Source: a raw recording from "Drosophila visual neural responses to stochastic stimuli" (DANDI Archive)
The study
The authors altered ion channel expression in single cell types of the fly's motion-detection circuit to ask how the timing of excitatory and inhibitory inputs relates to the speed tuning of the direction-selective T4 (light-edge) and T5 (dark-edge) neurons.

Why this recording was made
It is one of many, and by its label a genetic control: CT1 driver with no manipulation, in a living female Drosophila. T4 and T5 express GCaMP6f, brighter when calcium rises, imaged by two-photon (930 nm) in the optic lobe. Left: fluorescence at fixed contrast. Right: dF/F against each pixel's 25th percentile in this clip, from -41.1% (black) to +446.4% (white). The session used visual stimuli including isolated bars, but what was shown in this clip, and when, is not stored. The clip covers 0 to 59.69 s, the first 780 of 12762 raw frames, 4 averaged per frame (about 0.31 s), assuming 13 Hz (the series header says 3 Hz). Averaging and smoothing hide fast events. Stored frames appear motion-corrected, so black margins and jumps may occur; stripes or uniform flicker are probably stray stimulus light. No scale; orientation uncertain; no structures labelled.
Question for this recording: where and when does T4/T5 calcium signal change in this control fly during the session's first minute, if at all?

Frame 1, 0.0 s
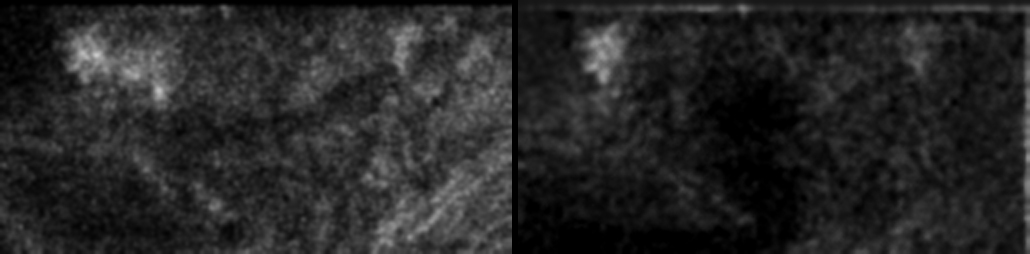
T4 and T5 neurons compute local motion in the fly's optic lobe. T4 dendrites in the medulla detect moving light edges, T5 dendrites in the lobula detect moving dark edges, and both send axons to the four lobula plate layers, each layer holding terminals tuned to one direction. From other work, each dendrite combines excitatory and inhibitory inputs from neighbouring points in visual space with different delays, so input timing should shape the preferred speed. CT1 is a large inhibitory amacrine neuron supplying GABA to both cell types; here it carries only the driver, so its inhibition should be essentially normal and this fly sets the baseline for the channel manipulations.

As the clip opens, calcium is already raised in one compact group of processes, where GCaMP6f is bright and clearly above its own clip baseline; a fainter patch lies farther across the neuropil. An adjoining stretch is just as bright in raw fluorescence but barely raised in dF/F, so its brightness mostly reflects dense labelled processes or resting calcium. Elsewhere, including the close-up, T4/T5 are near or below baseline. The parallel streaks are probably fibre bundles. Such local activity could be a visual response or spontaneous; without stimulus timing, neither can be assigned.

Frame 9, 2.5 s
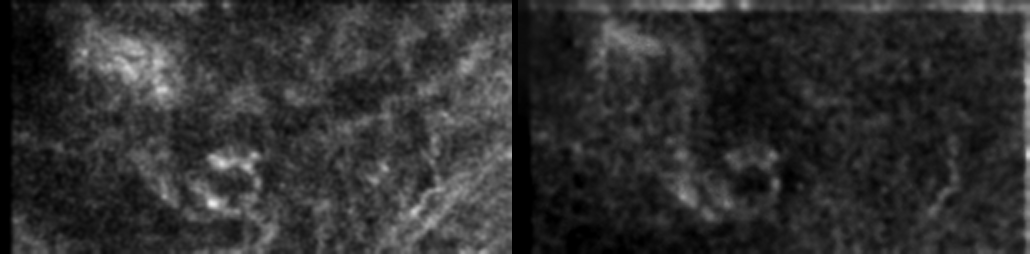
Tissue movement, more than neuronal firing, probably explains most of this interval: the brain seems to drift through the focal plane, so different T4/T5 processes come into view. The far patch is lost by 0.9 s, while a ring of labelled material with a dark centre emerges and becomes distinct by 1.5 s. A thin, winding neurite appears near the fibre bundle, and a curved process beside the bright cluster shows briefly, then fades by 2.2 s. Such structures come and go across separate parts of the neuropil as the stored frame shifts, which fits a change of depth better than local synaptic drive. The ring could be labelled cytoplasm around a nucleus or neurites around an unlabelled profile.

The bright cluster persists in raw fluorescence while its dF/F weakens and moves within it. The raised calcium I inferred at the start may therefore partly reflect displaced tissue. A real calcium decline remains possible, but no clear visual response can be identified.

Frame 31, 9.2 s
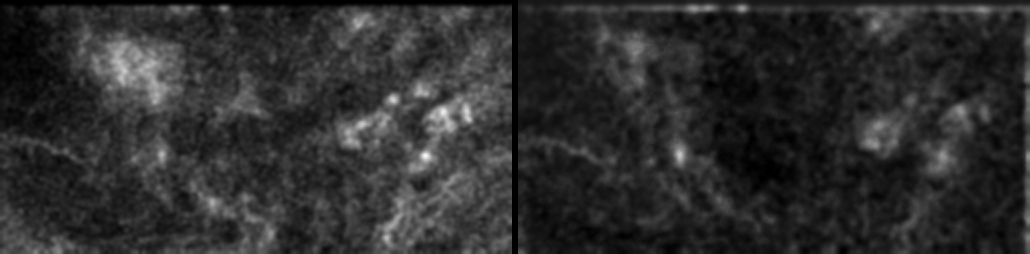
A local calcium rise in a subset of T4/T5 processes is probably the first visual response of the clip. Between 8.0 and 9.2 s, several separate clumps beside the fibre bundle, and a weaker patch farther off, brighten in both raw fluorescence and dF/F. The long-standing bright cluster and the curved strand below it stay in place, so a whole-frame shift is a poor explanation. Other flies recorded with this protocol also begin to brighten between about 8 and 9.5 s; drift in one brain would not do that, but a shared stimulus would. Clustered activation then fits neighbouring columns receiving common visual drive. The fibres next to the clumps also change, perhaps as individual axons fill with calcium, although a small local change of depth cannot be excluded.

Before this, the neuropil is comparatively quiet. The winding neurite is lost by 4.6 s and the ring by 5.8 s, while a thin process on the opposite side is visible from 3.7 s onward. This gradual exchange fits continued slow drift. The lasting cluster shows no clear new calcium rise.

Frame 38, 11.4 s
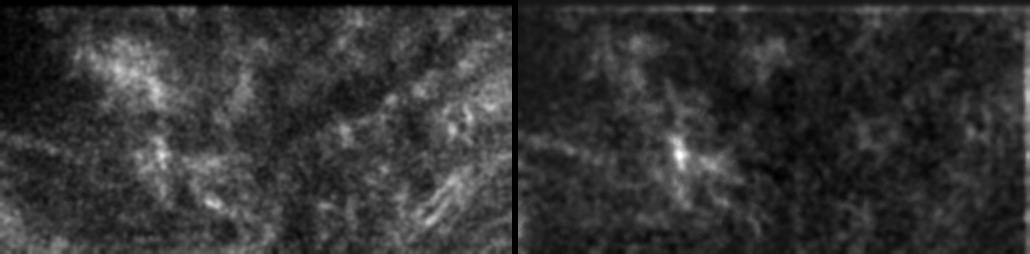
The clumped T4/T5 processes beside the fibre bundle complete a rise and fall, as expected of a calcium transient. Their signal peaks at about 9.5–10.2 s, near 190% dF/F in the main clump, weakens by 10.5 s and is close to the surrounding level by 11.4 s, in both raw fluorescence and dF/F. A fall over 1–2 s is compatible with drive that tapers off, blurred by GCaMP6f and averaging. The main clump changes from a hollow ring to a V-shaped pair of strands as it fades. Neurites in one clump that peak at slightly different times would do this, because different directions and polarities are carried by different T4/T5 cells packed together. A small change of depth could add to it, but the fibres stay aligned and other flies are active over the same seconds, so visual drive is the better reading.

As the clumps fade, the strand below the lasting cluster brightens and a side branch emerges from about 10.5 s, while a diffuse patch across from the lasting cluster rises to about 100% by 10.8 s and then weakens. Sequential activation of different columns fits this order.

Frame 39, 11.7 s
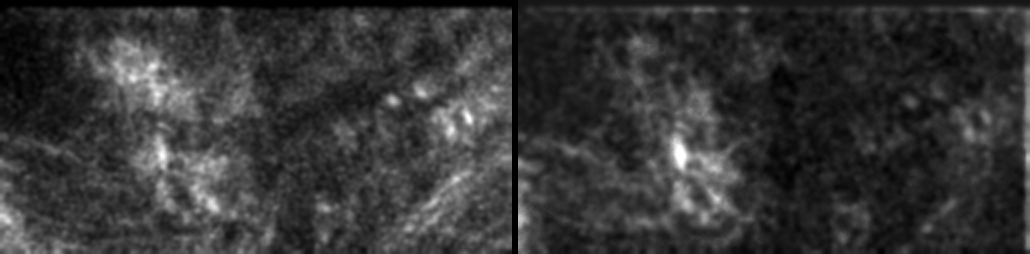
Calcium probably rises further in the branched group of T4/T5 processes below the lasting cluster, making it the strongest dF/F signal in the field. The core of the strand goes from about 190% to 310% dF/F between 11.1 and 11.7 s while staying in place. Its side branch broadens, and a second arm and several small spots appear below it. Labelled tissue at the far edge of the field, beyond the branched group, begins to brighten with them. Shared synaptic drive to neighbouring columns could raise calcium in all of them together, and other flies recorded with this protocol become active at the same end of the field at about this time.

A change of depth could still contribute. In raw fluorescence the strand gains less than the material around it, and the arms are partly redrawn rather than simply brightened. Paired spots also sharpen beside the distant fibre bundle, so the fading there was not a lasting return to baseline. A smooth decay with the branch pattern unchanged would favour calcium.

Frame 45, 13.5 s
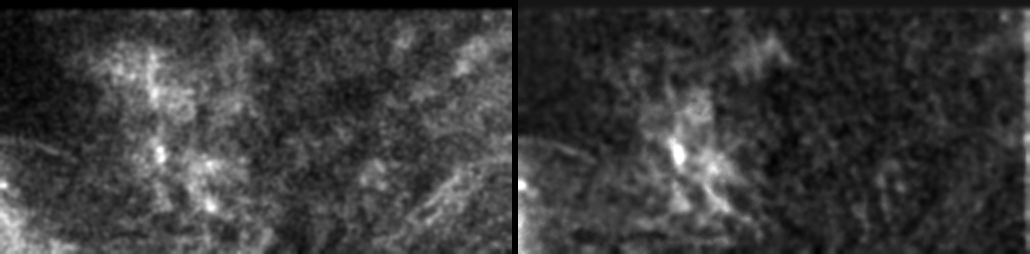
A wave of calcium sweeps through T4/T5 processes from the branched group toward the fibre bundle, as columns would if a moving edge crossed their receptive fields in turn. Small spots next to the branched group appear at 12.0 s, a compact forked patch follows at 12.3 s, its neighbour nearer the bundle lights at 12.6 s, and only thin strands remain by 12.9 s. The bright zone advances by roughly 7% of the field width per 0.3 s frame, in raw fluorescence and dF/F alike. The branched group and lasting cluster hardly move, so this is not a whole-frame jump. Other flies recorded with this protocol show an activity sweep in the same sense at the same time, which oblique drift in one brain cannot explain. The wave runs along a narrow band, probably one lobula plate layer, since from other work each layer holds terminals of one preferred direction (PMC5582866).

The clumps beside the bundle brighten again at 12.3 s and largely fade by 13.2 s, overlapping with the wave and perhaps sharing its drive.

The branched group keeps its main pattern without the decay I was looking for, so either its drive is sustained or its processes simply remain in focus.

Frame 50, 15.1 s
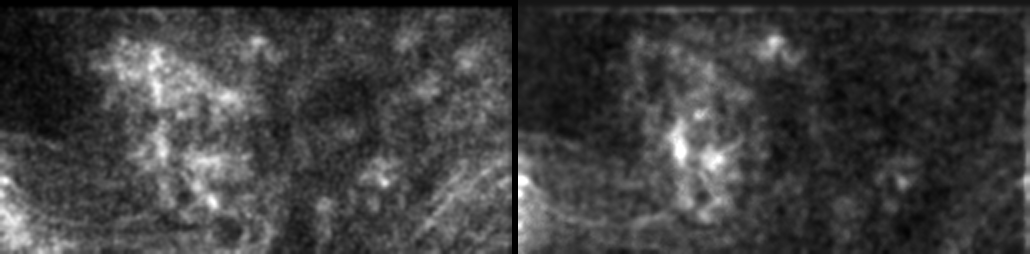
Calcium remains high in the branched T4/T5 group, with no clear decay more than 3 s after its rise. The core stays bright and in place from 13.5 to 15.1 s. After a brief drive, GCaMP6f should have dimmed noticeably by now, so either synaptic input continues or these processes have simply stayed in the focal plane. The long diagonal branch seen at 13.5 s becomes a shorter, looped outline by 14.2 s, and the arm above the core sharpens at 13.8 s, then turns diffuse; this redrawing still points to some tissue movement, and the stored frame shifts at about the same time.

A separate small patch, across from the lasting cluster, offers better evidence of local activity: it fades by 14.5 s, then returns as a compact spot by 15.1 s in both raw fluorescence and dF/F. The clumps beside the fibre bundle also regain some signal by 15.1 s. Shared visual drive could link the two, but widely separated changes also fit returning depth.

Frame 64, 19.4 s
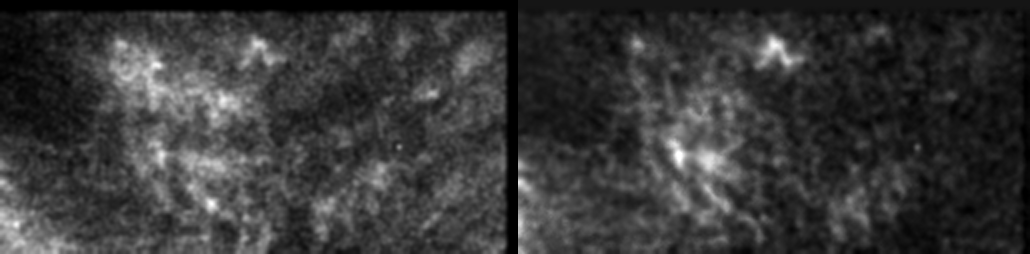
Calcium probably rises and then holds in the small T4/T5 patch across from the lasting cluster. It strengthens from about 180% to 275% dF/F between 15.1 and 15.7 s, also in raw fluorescence, and its forked outline, faintly present at the start, brightens in place rather than being redrawn. That is good support for calcium. The patch then stays near 270–310% until 19.1 s and dips only slightly, to about 230–240%, by 19.4 s, when its side lobe looks fainter. A plateau of about 4 s needs continued or repeated drive, or simply processes that came into focus and stayed there.

The branched group stays raised, but its core slowly dims while the strands below lengthen. The clumps beside the fibre bundle change form repeatedly, sharpening at 18.8 s and blurring by 19.4 s, as the bundle itself fades. The tissue sits slightly displaced during these seconds, so movement contributes there, although separate processes could also be driven at different moments. They do not follow the steady patch, which weakens the shared drive I suggested at 15.1 s.

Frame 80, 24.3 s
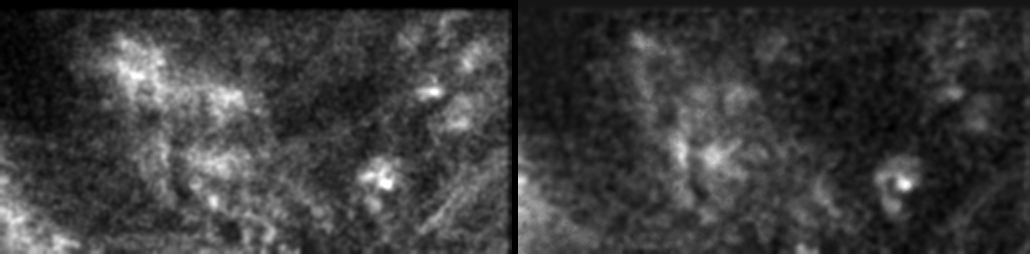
Calcium probably falls in the small forked T4/T5 patch across from the lasting cluster, ending its long plateau. The patch is near 265% dF/F at 20.3 and 21.5 s, then dims in place to about 170% at 22.5 s and 80% at 24.3 s, in raw fluorescence too, keeping a recognisable fork until about 22.8 s. Dimming before losing its outline fits calcium clearance, but about 3 s is slow for GCaMP6f alone, so drive probably tapers off, or the patch slowly leaves focus.

Meanwhile calcium rises beside the fibre bundle. Spots farther across flare at 21.8 s, and the clumps condense by 22.8 s into a compact cluster at about 190% dF/F that is still bright at 24.3 s as a ring with one intense spot. Other flies recorded with this protocol also gain activity at about 21.5–22.5 s, so shared visual drive is more likely than drift, though the returning fibres leave some room for depth change. By 24.3 s faint new signal appears between the branched group and the cluster. The branched group keeps its core while its lower strands shorten and fade.

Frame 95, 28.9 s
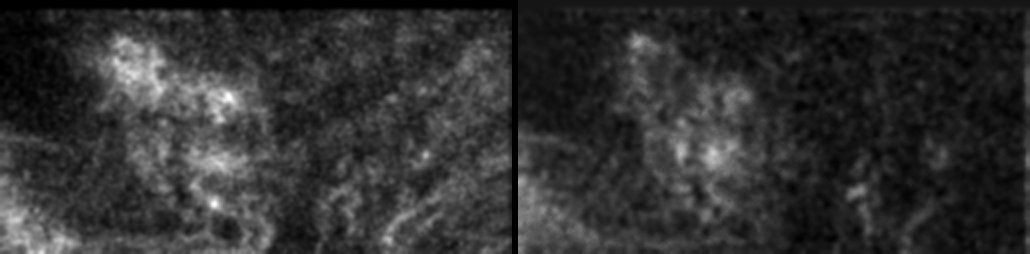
A second wave of calcium crosses the T4/T5 processes toward the fibre bundle, then that side of the neuropil falls quiet. The signal that appears next to the branched group at 24.3 s moves into a chain of processes reaching the compact cluster at 24.6 s and to the cluster and a thin neurite beyond it at 24.9 s, with weaker strands nearer the bundle at 25.2 s. This is the direction and roughly the path of the wave at 12.0–12.9 s, some 12.3 s later, and other flies recorded with this protocol show the same repeat, so a moving visual edge is the likely cause.

The compact cluster then drops from about 190% dF/F at 24.9 s to 80% at 25.2 s and near baseline by 25.8 s. Drift need not explain this: from other work, GCaMP6f decays at about 1–5 per second at 20 °C (PMC5138832), and the quiet tissue on the bundle side again looks much as it did before the first response. A looped process sharpens by 28.3 s and a small spot near the bundle changes form; neither is a convincing transient.

The branched group keeps its core, which begins to dim, and the lasting cluster barely changes in raw fluorescence.

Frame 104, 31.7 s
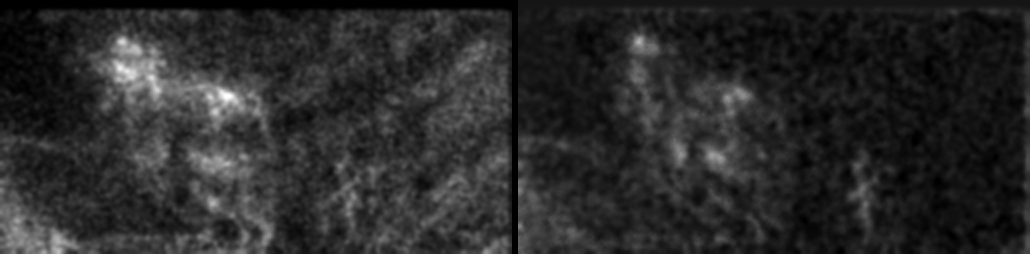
Calcium probably declines gradually in the branched T4/T5 group. Its core and a side arm sharpen briefly at 29.5 s, then dF/F weakens from over 200% to about 90–100% and the diffuse signal around them thins out, leaving two modest spots by 31.7 s that have stayed in place. Slow dimming with the main pattern kept fits tapering drive, and other flies recorded with this protocol also decline between about 25 and 32 s. Labelled tissue at the far edge of the field, beyond the branched group, dims over the same period, so a slow loss of focus on that side could add to it. General bleaching is unlikely, because resting fluorescence beside the fibre bundle is the same as it was at 4–8 s.

Beside the bundle, a forked process brightens at 29.5 s, is nearly lost by 30.2 s and returns by 30.8 s, with crossing branches at 31.7 s. These changes are weak, and either repeated drive or slight movement could cause them. The small spot nearby is gone by 29.8 s, and the neuropil beyond stays near baseline.

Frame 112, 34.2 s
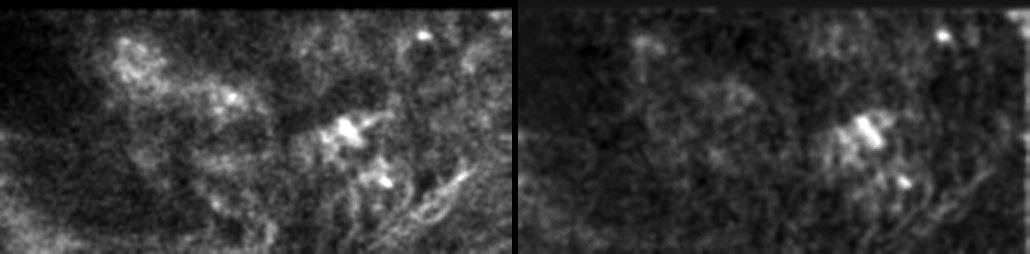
A wave of calcium enters the T4/T5 processes beside the fibre bundle and moves away from it, opposite to the waves at 12 and 24.6 s. That side stays near baseline until 33.2 s, apart from a change in the bundle from 32.6 s. By 33.5–33.8 s the bundle with fine side processes, a distant compact spot and a bent strand stand out, and by 34.2 s the strand has weakened while a thick oblique bar farther from the bundle reaches about 270% dF/F, with another spot nearer the bundle. Neighbouring columns driven in turn by a moving edge would produce this change within about 0.3 s. Other flies recorded with this protocol show a sweep at this moment, most of them clearly in the same sense, so tissue movement is an unlikely main cause. The band carrying it lies closer to the lasting cluster than the one used at 12 s, as expected if terminals with opposite preferred directions occupy different lobula plate layers (PMC5582866).

The distant spot holds its place and shape, as a fixed terminal would.

The branched group continues to dim, while the lasting cluster stays bright in raw fluorescence.

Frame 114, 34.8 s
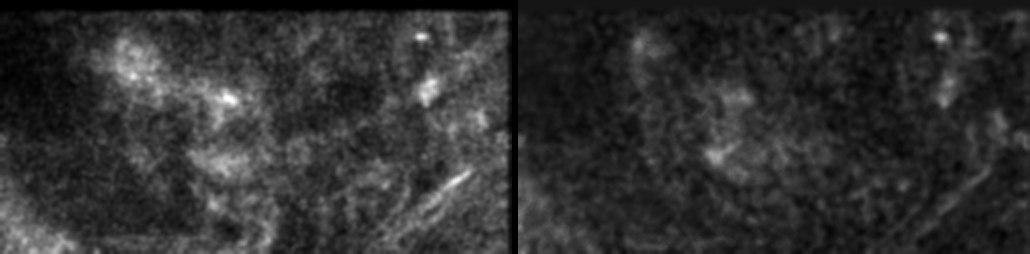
The calcium wave passes on from the thick T4/T5 bar to processes farther from the fibre bundle. The bar falls from about 270% dF/F at 34.2 s to 70% at 34.5 s and baseline at 34.8 s; a loss of this speed is within the GCaMP6f decay range reported elsewhere (about 1–5 per second at 20 °C, PMC5138832), so it needs no movement. Strands next to it light at 34.5 s, and at 34.8 s a V-shaped patch in the branched group nearly doubles its dF/F. This ordered shift away from the bundle is what columns driven in turn by a moving edge would show. A far patch flares at 34.5 s level with those strands, so a second row of processes probably carries the same wave.

The small spot near the bundle dims in place with its elongated shape still visible at 34.5 s, as calcium clearance would do. The distant spot holds near 230% dF/F until 34.5 s and weakens by 34.8 s, while another spot appears near it. The bundle remains visible throughout; the slight frame shift at this time is too small to explain the sequence.

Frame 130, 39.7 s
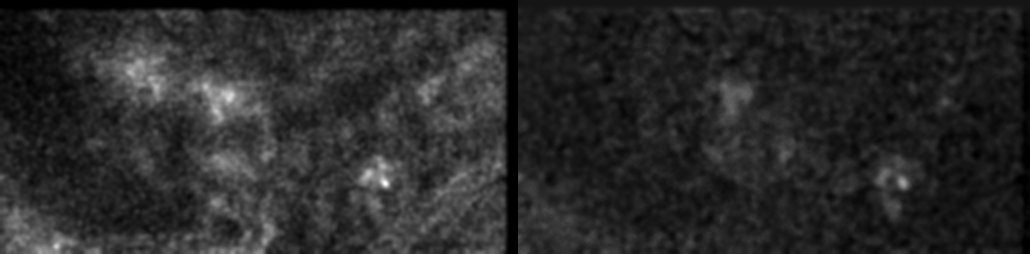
Calcium rises twice in a compact T4/T5 cluster beside the fibre bundle, in nearly the same arrangement it showed at 23–24 s. Its spots climb from about 40% dF/F at 34.8 s to 150% at 36.3 s, fall to 30% by 37.8 s, and rise again to about 110% at 39.1 s, still raised at 39.7 s, in raw fluorescence too. A return of the same pattern in the same place is what fixed processes driven repeatedly would do; drift would have to bring the tissue back exactly each time.

Two patches farther along the neuropil are strongest at 37.2–37.5 s, as the cluster fades, and both lose more than half their signal by 38.2 s, compatible with GCaMP6f clearance. The farther one had already been raised at 34.8–35.1 s. This alternation could reflect terminals preferring different directions or edges, or different points in space. What drives these later, stationary events is uncertain, since no clear sweep accompanies them.

The branched group peaks at about 35.1 s, as the wave from the bundle reaches it, then continues to decline; the lasting cluster stays bright in raw fluorescence.

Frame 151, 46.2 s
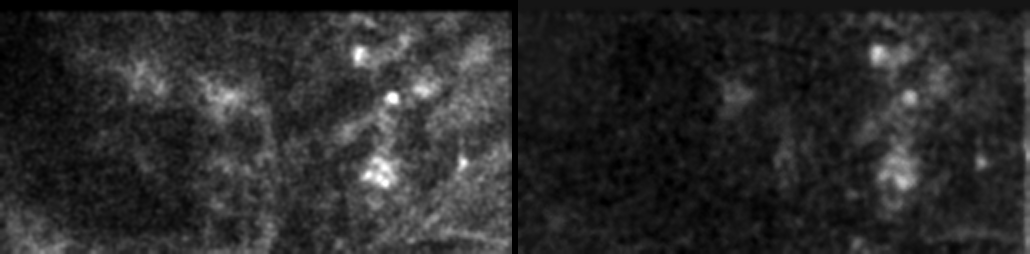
Calcium rises and falls again in the compact T4/T5 cluster beside the fibre bundle, strengthening the case for repeated drive. The cluster fluctuates after 39.7 s, falls to about 40% dF/F by 41.8 s, is bright again at 42.5–43.1 s (near 160%), dips at 43.7 s, returns at 44.0 s and weakens by 44.9 s, in both raw fluorescence and dF/F. Its brightest spot and the loop beneath it return in the same arrangement while the neuropil farther along stays quiet, as expected of fixed processes receiving recurrent input.

The change by 46.2 s is different. Separate spots and patches light across the neuropil, a thin process appears near the bundle and the cluster reaches about 170%. Several columns are probably activated together, because other flies recorded with this protocol also become active at about 45.5–46.5 s. The stored frame shifts slightly, so movement may alter the fibre texture, but it would not be timed alike in different animals.

The strands below the lasting cluster fade. Only the part of that cluster nearer the bundle keeps a raised dF/F; the rest has fallen to its clip baseline.

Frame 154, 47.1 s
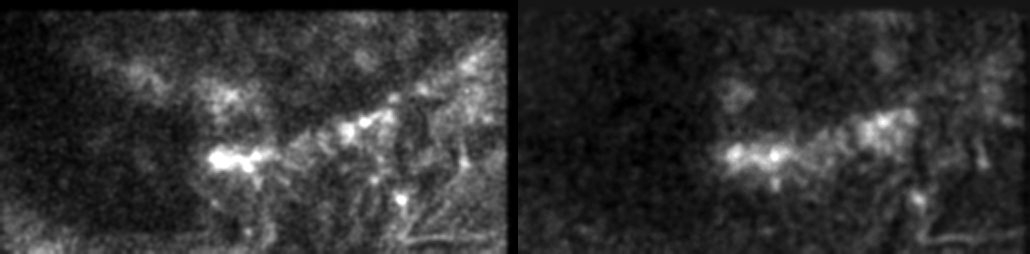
A wave of calcium sweeps along a continuous band of T4/T5 processes away from the fibre bundle, as columns driven in sequence by a moving edge would. The segment nearest the bundle lights up first, at 46.5 s; by 46.8 s the middle reaches about 300% dF/F, and by 47.1 s the brightest part lies just below the lasting cluster while the middle has fallen by half. The wave covers about 13% of the field width per 0.3 s frame. It follows nearly the same path, in the same direction, as the wave at 33.8–34.8 s, 12.3 s earlier, and opposite to those at 12 and 24.6 s, and other flies recorded with this protocol sweep at about the same time. Neighbouring columns view neighbouring points in space, so this is the expected response to an edge or bar crossing the visual field. The lasting cluster stays in place and barely changes.

The compact cluster near the bundle breaks up by 46.5 s, and a thin process there, now sharply bent, stays bright; this could be an axon filling with calcium, with little need for movement. The fading of the middle is within the GCaMP6f range. Two spots at 46.2 s align with the band and were probably the start of this wave.

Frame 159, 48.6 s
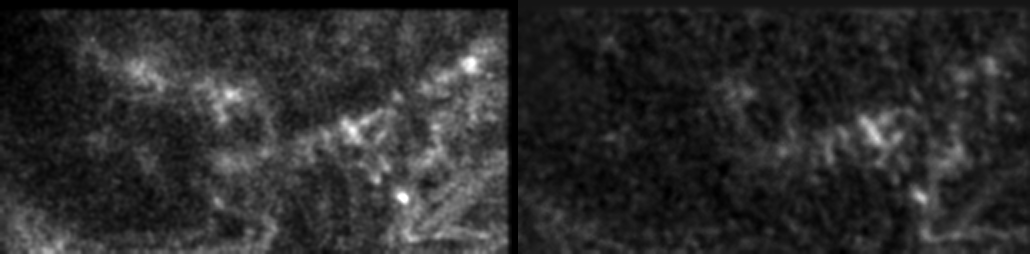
The calcium wave moves on past the T4/T5 processes below the lasting cluster. At 47.4 s their signal is weaker and strongest at the end away from the fibre bundle, and by 47.7–48.0 s it has dropped from about 210% to 60% and then 30% dF/F. A faint streak farther along rises only at 47.7 s and fades by 48.3 s, in step with the wave's earlier pace, so it is probably the same sweep reaching its last columns. Loss over about 0.6–0.9 s is compatible with GCaMP6f once an edge has passed, and the lasting cluster hardly changes, so tissue movement is not needed.

The processes nearer the bundle, where the wave began, stay raised, forming a ring at 48.0 s and an oblique bar at 48.3 s before weakening. They lie where the clumps brightened at 9–10 s, in a similar pattern, so renewed drive to the same neurites probably sustains them. Their changing outline may come from neighbouring neurites peaking at different moments, with small movement as an alternative.

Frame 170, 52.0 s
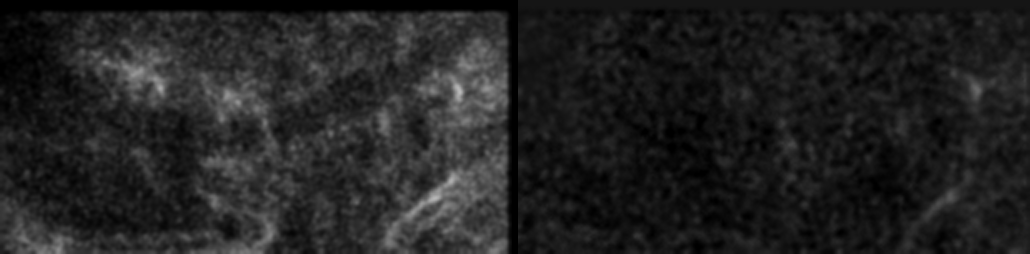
Calcium falls back to baseline in the T4/T5 processes beside the fibre bundle, leaving most of the neuropil quiet by 52.0 s. The oblique bar dims from 48.6 s, opens into a loop at 49.2 s, is diffuse by 49.8 s and is barely raised by 50.5 s. A fall over about 2 s fits drive that tapers off, and the faint patches farther along fade in the same period, as they would if shared input ended. Other flies recorded with this protocol also become quiet after about 49–51 s, so this is probably a pause in the visual stimulus.

Some tissue movement may contribute. The compact spot beside the bundle is lost between 50.5 and 51.4 s and the sharply bent process next to it disappears, while a thick oblique fibre stands out in the bundle, faintly raised in dF/F; one axon going quiet as another stays active would look similar. A short strand left in raw fluorescence has almost no dF/F signal, so it is probably labelled structure near resting calcium. The small forked spot that appears at the far edge by 52.0 s could be new activity or a process entering focus. The lasting cluster persists in raw fluorescence.

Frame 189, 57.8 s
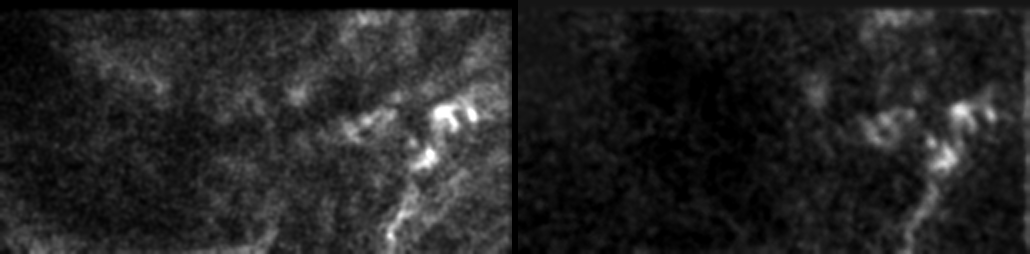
T4/T5 processes beside the fibre bundle stay quiet for about 5 s, then undergo a strong calcium rise between 56.9 and 57.8 s. Two clumps there become the brightest structures in the field, reaching about 150–165% dF/F, joined by a winding process running along the bundle, while weaker patches appear farther across the neuropil. The same clumps and winding process lit at 9.2–9.5 s, in closely matching shape and position, so fixed neurites are responding again rather than new tissue drifting into view. Other flies recorded with this protocol also brighten from about 57 s, which makes a repeated stimulus the likely cause. One small patch is already faintly raised at 56.9 s and brightens in place. Brightening of the process together with the clumps could mean that calcium rises through connected branches, or that neighbouring columns share visual drive.

The winding process is a different neurite from the fibre seen at 52.0 s, which fades into parallel strands during the quiet period. The far-edge spot is gone by 52.9 s, so it was not sustained activity. The lasting cluster has lost more than half its raw fluorescence since about 30 s, whereas resting tissue beside the bundle has lost about an eighth, so its dimming is local and not general bleaching.

